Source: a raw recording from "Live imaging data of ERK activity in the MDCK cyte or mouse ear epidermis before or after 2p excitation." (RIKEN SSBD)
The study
The authors use 2paRAF, a light-activated RAF1 switch built on CRY2 fused to mTagBFP2, which absorbs two-photon light and passes the energy to CRY2. Light recruits RAF1 to the plasma membrane, upstream of ERK. ERK activity is read as the FRET/CFP ratio of a nuclear sensor in MDCK cysts, mouse organoids and living mouse ear epidermis.

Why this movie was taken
It is the activation scan itself, aimed at one cell in the ear epidermis of a living mouse expressing 2paRAF and a nuclear ERK sensor (EKAREV-nls, inferred). Baseline and follow-up are separate recordings. Every frame delivers 810 nm light, from time 0; there is no pre-stimulus frame. One plane, 81 ms per scan, 30 frames about 1 s apart (0.8-1.5 s), 0 to 29.8 s. Field 8.7 x 11 µm, enlarged 8x. Only a hand-drawn region is illuminated; the black surround and its sharp border are not cell edges. Grey is the mean of the two sensor channels (CFP and FRET, inferred): sensor brightness, not ERK activity. About 24% of raw pixels saturate, so bright nuclei are flat white and changes inside them are hidden. TPA treatment is not stated.

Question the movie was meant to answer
None of its own; it records the light delivery. What, if anything, changes in the brightness, outline or position of the illuminated cell's signal during the scan?

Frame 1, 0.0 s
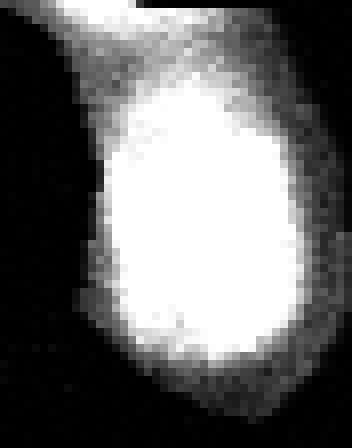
This is a single keratinocyte in the ear epidermis of a living mouse, carrying a light switch for the ERK pathway and a reporter of its output. In 2paRAF, mTagBFP2 absorbs two-photon light and passes the energy to CRY2. Activated CRY2 should draw RAF1 from the cytosol to the plasma membrane, where RAF1 can signal through MEK to ERK. Active ERK enters the nucleus and phosphorylates the sensor there, raising its FRET/CFP ratio. In other cells, CRY2 recruitment takes seconds, whereas the ERK response takes minutes, so this scan should catch the trigger rather than the response.

At this first exposure the sensor fills a compact, ovoid nucleus about 5 by 7 µm, as expected of a nuclear-localised reporter. The nucleus is largely saturated, so chromatin texture and small intensity changes inside it are lost. The dimmer rim is probably cytoplasm, its signal perhaps coming from mTagBFP2 spilling into the CFP channel, autofluorescence or nuclear blur. A second bright patch, cut off by the scan border, is probably a neighbour's nucleus, so this cell may not be the only one receiving light. Activation is just beginning, and summed sensor brightness cannot tell us whether ERK is already active.

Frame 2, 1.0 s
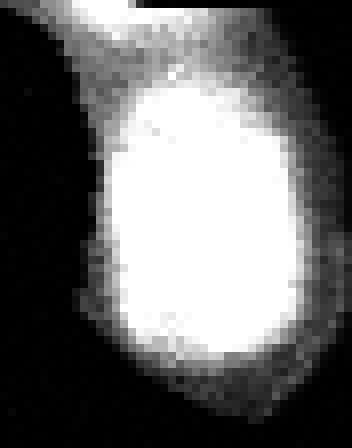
The keratinocyte has now had its second pulse of light, and its nucleus and dim rim look essentially unchanged. The nuclear border fills in by about 0.15 µm at the shoulder farther from the neighbour's patch and along the flank below it, while the opposite flank draws in by less than 0.1 µm. Because the two flanks shift the same way, this fits a sideways slip of the living ear of about 0.03 µm, plus scan noise, so it is not evidence of nuclear swelling or sensor redistribution.

A quiet nucleus is expected here. Each 81 ms scan is followed by nearly a second of darkness, but in fibroblasts RAF1 drawn to the membrane through CRY2 leaves it with a half-life of about 5 min, so successive pulses should add up (PMC3965503). RAF1 is probably starting to reach the membrane, but this sensor does not mark RAF1. The unsaturated nuclear edge and rim show no obvious bleaching after one scan, though saturation would hide a modest loss inside the nucleus.

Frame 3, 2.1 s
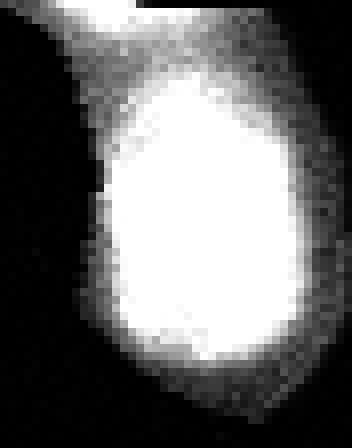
The keratinocyte has now taken a third pulse, and its sensor is still confined to the nucleus, with no sign of leakage into the cytoplasm or loss of signal. Only the nuclear pole facing the neighbour looks different: its blunt end becomes slightly more pointed, with the tip reaching one or two pixels (0.2-0.4 µm) further and both shoulders drawn in. The flanks and opposite pole stay within about a pixel, so the cell has not drifted as a whole.

The visible nuclear border is where the signal saturates, so noise or a slight depth shift in the living ear, which would cut this sloping end at a different level, could reshape it without real deformation. One frame is too little to call this a response to light. Any CRY2-driven move of RAF1 to the membrane is probably building, unseen by this sensor. The rim keeps its brightness, so bleaching remains undetectable there.

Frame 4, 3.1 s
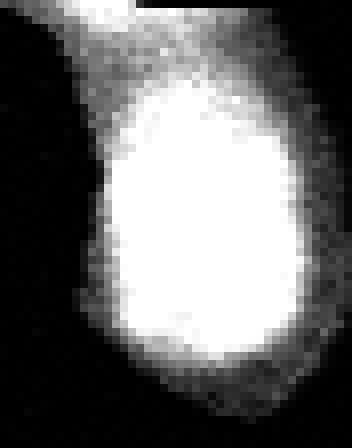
The keratinocyte has taken its fourth pulse and still shows no clear response: the sensor stays nuclear, and the flanks and far pole of the nucleus hold their places to within about a pixel. The pole facing the neighbour remains tapered, but its tip has pulled back by about a pixel (0.2 µm). One shoulder fills out slightly while the other recedes, so part of the previous frame's extension has reversed. That favours noise at the saturation edge, or slight tissue motion, over progressive light-driven reshaping of the nucleus.

The neighbour's bright patch also loses some signal along the scan border. A small depth shift could dim both facing edges, as could early bleaching, but the rim shows no sustained loss to support bleaching. Underneath, activated CRY2 is probably still accumulating and drawing RAF1 to the membrane. Three seconds is probably too soon for a substantial ERK response in the nucleus, and sensor brightness would not report one.

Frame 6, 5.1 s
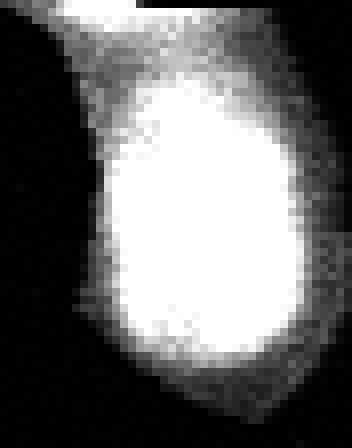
The keratinocyte has received two more pulses, six in all, and its sensor remains nuclear with no sustained change. The neighbour's patch has regained the signal it had lost along the scan border, already visible at 4.1 s and still there now. Bleached fluorophore would not normally recover like this, so the earlier dip was probably noise or a small depth shift in the living ear.

At the nuclear pole facing the neighbour, one shoulder becomes patchy while the other holds its place. The flanks stay within 0.04 µm on average and do not move as a pair, so there is neither swelling nor a clear slip of the tissue, and the patchiness is a local dip in sensor signal.

Activated CRY2 has probably recruited some RAF1 to the membrane by now, and MEK phosphorylation may be starting. Neither step is visible here, and summed sensor brightness cannot show whether ERK has followed.

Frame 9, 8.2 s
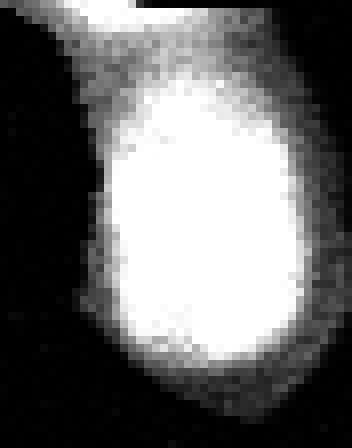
The keratinocyte has received nine pulses and shows no lasting change: its sensor stays nuclear, and the pole facing the neighbour rounds, tapers and partly refills from scan to scan without a trend. The flanks stay within 0.05 µm of where they were at 5.1 s, so the nucleus is neither swelling nor shrinking. The rim has not dimmed clearly, giving no sign of bleaching there.

Two small zones inside the nuclear edge, at the patchy shoulder and near the far pole, repeatedly drop just below saturation in the same places, more faintly now. Such recurrence suggests a little less sensor in the optical section there, perhaps because the nucleus is thinner or a nucleolus or dense chromatin excludes the protein. Saturation hides which.

By eight seconds, RAF1 recruitment is probably well under way and MEK phosphorylation may have begun. An unchanged sensor location fits this, because EKAREV-nls reports ERK through FRET rather than by moving.

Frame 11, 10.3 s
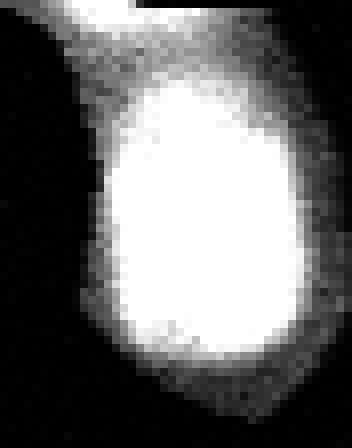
The keratinocyte has now taken eleven pulses, and its sensor remains in the nucleus with no sustained response. The nuclear pole facing the neighbour fills one shoulder slightly at 9.2 s, and by 10.3 s its tip has drawn back by up to 0.1 µm. The far pole also ends about 0.06 µm shorter and its border is dimmer, while the flanks hold. Both ends losing a little signal together could mean a slight depth shift, which shortens the saturated outline without any shrinkage of the nucleus.

The neighbour's patch and the dim zone between the two nuclei brighten briefly at 9.2 s, the patch by about 5%, and return to their usual level at 10.3 s. That is a passing rise rather than a repeat of the 3.1 s dip, and it fits small movements in the living ear. The cytoplasmic rim shows no clear loss. The weaker zone near the far pole persists, consistent with a fixed nuclear feature.

Underneath, RAF1 has probably gathered at the membrane and begun signalling to MEK, but neither step is visible here.

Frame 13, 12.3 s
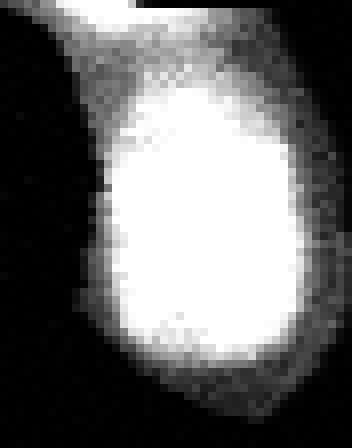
The keratinocyte has now taken thirteen pulses, and its sensor remains nuclear with no sustained change. The neighbour's patch stays at its usual brightness at 11.3 s and 12.3 s, which argues against progressive bleaching there. Over the same two seconds, the nuclear pole facing the neighbour loses a few per cent of its signal while the border of the far pole regains a few, and the flanks barely move.

Opposite changes at the two ends could come from a very slight slide of the nucleus away from the neighbour, as tissue in a living ear can do, rather than from nuclear shrinkage. The shift would be only about 0.01-0.02 µm, so noise at the saturation edge could explain it as well. The weaker zones persist near the shoulder and far pole.

RAF1-to-MEK signalling is probably building, but this summed signal cannot show it.

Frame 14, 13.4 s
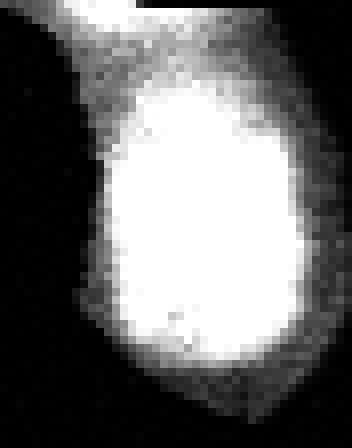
The keratinocyte has taken its fourteenth pulse with no sustained change: its sensor stays nuclear and the flanks hold to within about 0.02 µm. The nuclear pole facing the neighbour and most of the far pole both reach out by less than 0.1 µm, and both borders brighten by a few per cent, while the neighbour's patch keeps its place and brightness. The nucleus lengthening slightly at both ends in one scan fits noise or a small depth change that brings a fuller section of it into focus, not a slide of the tissue.

At the pole facing the neighbour, the patchy shoulder fills in, while the weaker zone near the far pole becomes a little more distinct. Such opposite local changes argue against uniform bleaching, and the cytoplasmic rim shows no clear loss.

RAF1 is probably still at the membrane, with each pulse renewing CRY2 activation, and MEK phosphorylation may be building. Any early ERK response would require the FRET/CFP ratio to detect.

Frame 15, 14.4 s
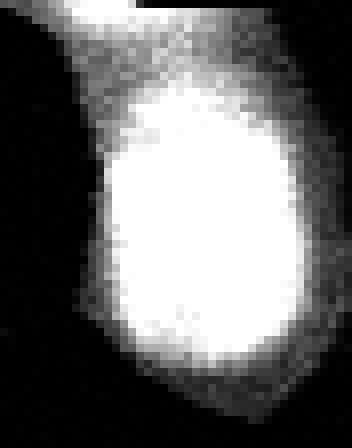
The keratinocyte has taken its fifteenth pulse, halfway through the scan, and its sensor remains nuclear with no sustained response. The saturated tip of the pole facing the neighbour reaches slightly further, but the pole as a whole does not brighten, and the far pole holds to within about 0.02 µm. The neighbour's patch dims by about 3%. With neither nuclear pole shifting to match, that dip does not show a slide of the tissue, and a small depth change or noise is enough to explain it. The flanks stay within about 0.02 µm, giving no sign of swelling or shrinkage.

The weaker zone at the shoulder reopens while the one near the far pole fades, reversing their changes in the last frame. Their recurrence still suggests fixed nuclear features, with visibility varying through noise or slight motion. The cytoplasmic rim shows no clear loss.

RAF1 recruitment is probably well established, but any signal passing through MEK to ERK remains invisible here.

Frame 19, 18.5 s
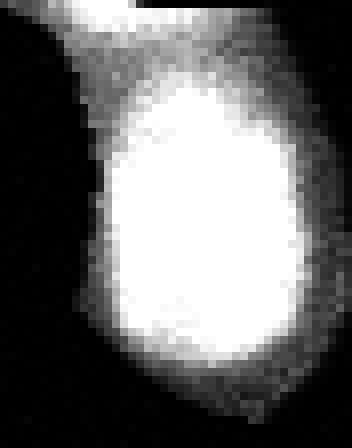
The keratinocyte has now taken nineteen pulses, and its sensor stays nuclear with no sustained response. The nuclear pole facing the neighbour is more tapered at 18.5 s: the border at the shoulder opposite the patchy one, steady through 17.5 s, dims by about 4% in the last scan, and the edge of the patchy shoulder draws in by about 0.1 µm, while the tip and far pole hold. This resembles the reversible tapering at 2.1 s, so a new deformation is not established.

The neighbour's patch regains signal along the scan border by 16.4-17.5 s, then loses a little at 18.5 s, without matching movement of either nuclear pole. Slight depth changes or noise at the saturation edge can explain this flicker. The patchy shoulder stays weak through 17.5 s, then partly fills inside its edge. The rim shows no clear dimming, so bleaching there remains undetected.

MEK is probably being activated by membrane RAF1 by now, but neither that step nor early ERK activation can be read from summed brightness.

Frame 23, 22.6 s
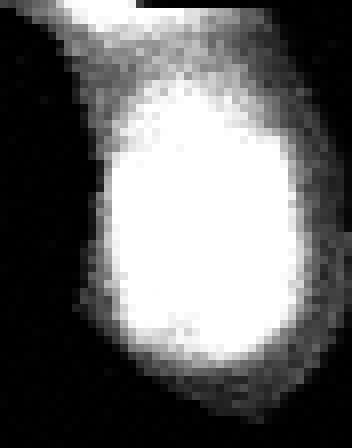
The keratinocyte has now taken twenty-three pulses, and its sensor remains nuclear with no sustained response. The tapering noted at 18.5 s did not develop: the nuclear shoulder that had drawn in alternates from scan to scan, filling at 19.5 s, drawing in at 20.6 s, filling again at 21.6 s and drawing in at 22.6 s. At 21.6 and 22.6 s, both flanks of the nucleus's far half sit about 0.05 µm toward the side of the patchy shoulder, while the half facing the neighbour does not share the shift. A paired offset fits slight tissue motion during the scan better than swelling.

The neighbour's patch stays within about 2% of one level and the rim shows no clear loss, so bleaching still has no support there. Both weaker nuclear zones are evident at 22.6 s, still in their original places, which strengthens the case for fixed nuclear features.

RAF1 recruitment may be near its plateau, with MEK activation probably growing and early ERK phosphorylation possible. The unchanged sensor location neither confirms nor excludes this.

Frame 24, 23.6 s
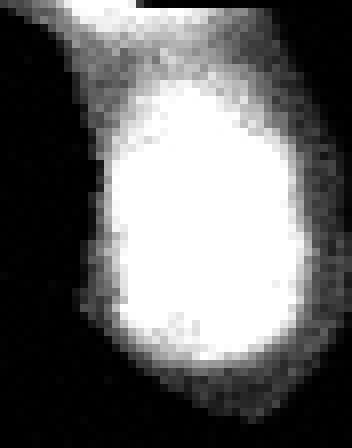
The keratinocyte has taken its twenty-fourth pulse, and its sensor remains nuclear with no sustained response. Both flanks of the nucleus's far half move about 0.1 µm toward the side away from the patchy shoulder, reversing and overshooting the offset of the previous two scans, while the half facing the neighbour barely shifts. A paired offset like this does not fit swelling. Because the scan builds the image over 81 ms, pulse or breathing movement in the ear could displace part of a nucleus without deforming it, but that is a guess.

At the pole facing the neighbour, the patchy shoulder weakens while the opposite one fills in slightly, as a shift in that direction could produce. The far pole and the neighbour's patch hold their signal. Both weaker nuclear zones persist, and the rim shows no clear bleaching.

RAF1 probably remains at the membrane, driving MEK. Any early ERK phosphorylation would have to be sought in the FRET/CFP ratio.

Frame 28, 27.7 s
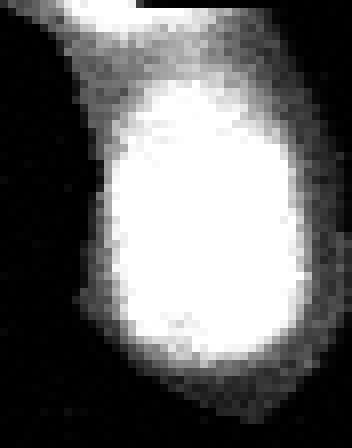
The keratinocyte has now taken twenty-eight pulses, and its sensor remains nuclear, but a small sustained shift has emerged. Compared with the first ten seconds, the border has dimmed by about 11% along the patchy side of the half facing the neighbour and by about 4% at the pole there, while the far pole's border has brightened by about 4%. This pattern fits a slow slide of the tissue, roughly 0.05 µm, away from the neighbour and the patchy side. Beyond it, the unsaturated signal is about 3% weaker since 22.6 s. A slight depth change or mild bleaching could cause that, but the rim and the neighbour's patch have not dimmed, which argues against uniform bleaching. On top of this, the shoulder opposite the patchy one fills out by 27.7 s.

The nucleus shows no sign of acute photodamage: it neither swells, blebs nor visibly spills sensor into the cytoplasm, and the weaker zones persist. Saturation could still hide modest bleaching inside it.

In other cells, membrane-recruited RAF1 must become active and pass its signal through MEK before ERK phosphorylates nuclear targets. That relay is probably under way, but ERK could be rising or still at baseline without changing what this summed signal shows.

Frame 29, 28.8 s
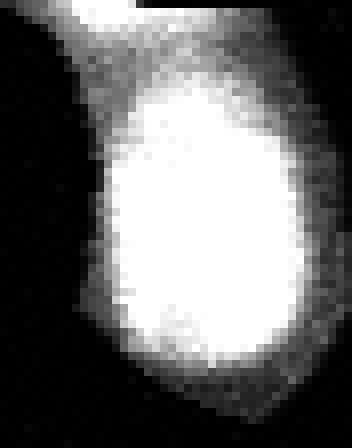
The keratinocyte has taken its twenty-ninth pulse, with one left, and its sensor remains nuclear with no sustained response. The nuclear pole facing the neighbour tapers again: the shoulder opposite the patchy one draws in by a pixel or two (0.2-0.4 µm) and the tip by about one, undoing the rounding at 27.7 s. The flanks stay within about a pixel, so the nucleus is neither swelling nor shrinking.

The neighbour's patch and the weaker zone near the far pole also dim slightly, while the patchy shoulder fills in. Such mixed changes fit noise or a slight depth shift in the living ear better than uniform bleaching, and the cytoplasmic rim shows no clear loss.

Photoactivated CRY2 persists for minutes in other cells, so RAF1 should stay at the membrane after the last pulse. Most of the ERK response therefore probably lies ahead, in the follow-up FRET/CFP recording.

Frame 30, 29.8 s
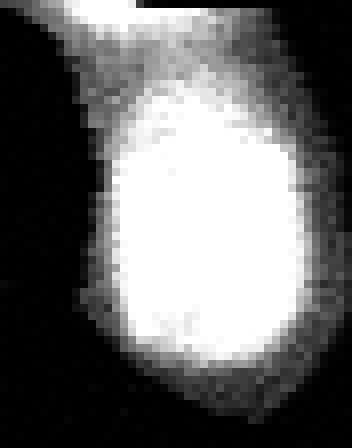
The keratinocyte takes its thirtieth and last pulse, and its sensor is still confined to the nucleus. The half of the nucleus facing the neighbour steps about 0.05-0.1 µm toward the side away from the patchy shoulder: its border dims by about 14% on the patchy side and brightens by about 11% on the other. Such a paired offset fits tissue motion, not swelling. The edge of the patchy shoulder draws in again, while the weaker zone near the far pole fades. The neighbour's patch regains signal along the scan border, so its latest dip also reversed, and the rim has not dimmed.

Across the scan, the nucleus keeps its shape to within about 0.2 µm but ends displaced by roughly 0.1 µm, away from the neighbour and the patchy side. The few-per-cent loss of unsaturated signal seen at 27.7 s has partly reversed, which favours slight movement over bleaching. The light therefore caused no obvious acute damage, though saturation could hide modest internal changes.

This does not mean that the pathway stayed silent. RAF1 has probably reached the membrane and begun driving MEK. Whether ERK follows must be read from the FRET/CFP ratio, compared with the separate baseline recording.

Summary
In this ear keratinocyte, 2paRAF links light to ERK: mTagBFP2 absorbs two-photon light and excites CRY2, which should draw RAF1 to the plasma membrane to signal through MEK. Active ERK would then phosphorylate the nuclear sensor and raise its FRET/CFP ratio. In fibroblasts with a related CRY2-RAF1 switch, three 80 ms blue-light pulses brought half of the RAF1 to the membrane, it left with a half-life of about 5 min, and ERK accumulation in the nucleus was clear after 5 min (PMC3965503). This movie therefore probably catches the trigger more than the response.

From 0 to 29.8 s the cell received thirty pulses, and its sensor stayed in the nucleus. The pole facing the neighbour tapered and refilled repeatedly (2.1, 18.5 and 28.8 s). Paired flank offsets of about 0.05-0.1 µm (21.6-22.6 s one way, 23.6 and 29.8 s the other) fit slight tissue motion better than swelling. Beneath this flicker the nucleus slid slowly, by roughly 0.1 µm in all, away from the neighbour and the patchy shoulder. The neighbour's patch dimmed and recovered (3.1 to 4.1 s) and was no dimmer at the end, which argues against bleaching there. RAF1 recruitment and MEK activation are inferred; neither was visible.

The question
The signal stays nuclear and its outline keeps its shape, but two small changes persist. First, position: border signal falls on the patchy side and at the pole facing the neighbour, and rises at the far pole, a displacement of roughly 0.1 µm by the end, probably tissue drift. Second, brightness: apart from that drift, the unsaturated signal of the cell, mainly at the nuclear edge and between the two nuclei, is about 2-3% weaker from 22.6 to 27.7 s than in the first ten seconds, then partly recovers. The outer rim and the neighbour do not dim, so a slight depth shift is likelier than bleaching, though a few per cent of bleaching cannot be excluded. The movie answers clearly for large movements or deformation, but only partly for brightness, because saturation hides changes inside the nucleus. It cannot tell whether the light activated ERK: it shows summed brightness, has no unstimulated frame and does not mark RAF1.

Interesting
1. The nucleus has a weaker zone near its far pole, recurring in place from 0.0 to 29.8 s. It may be a nucleolus or dense chromatin excluding the sensor, or a thinner part of the nucleus. I am moderately sure it is structural, but unsure which. An unsaturated z-stack with DNA and nucleolar markers would tell.

2. A second bright patch, probably a neighbour's nucleus, lies partly inside the illuminated region throughout. That cell might be activated directly, which could be mistaken for ERK activity spreading between cells, as it does spontaneously in mouse ear epidermis (PMC4337632). I am fairly sure it is illuminated, but not that it responds. Compare its FRET/CFP ratio with and without the overlap, and with EGFR signalling blocked.

3. The dim signal is nearly three times stronger between the two nuclei than along the outer flank. It could be blur from both nuclei, overlapping cytoplasm or more mTagBFP2; blur seems likeliest, with low confidence. Test it with a membrane marker, a z-stack and cells lacking 2paRAF.

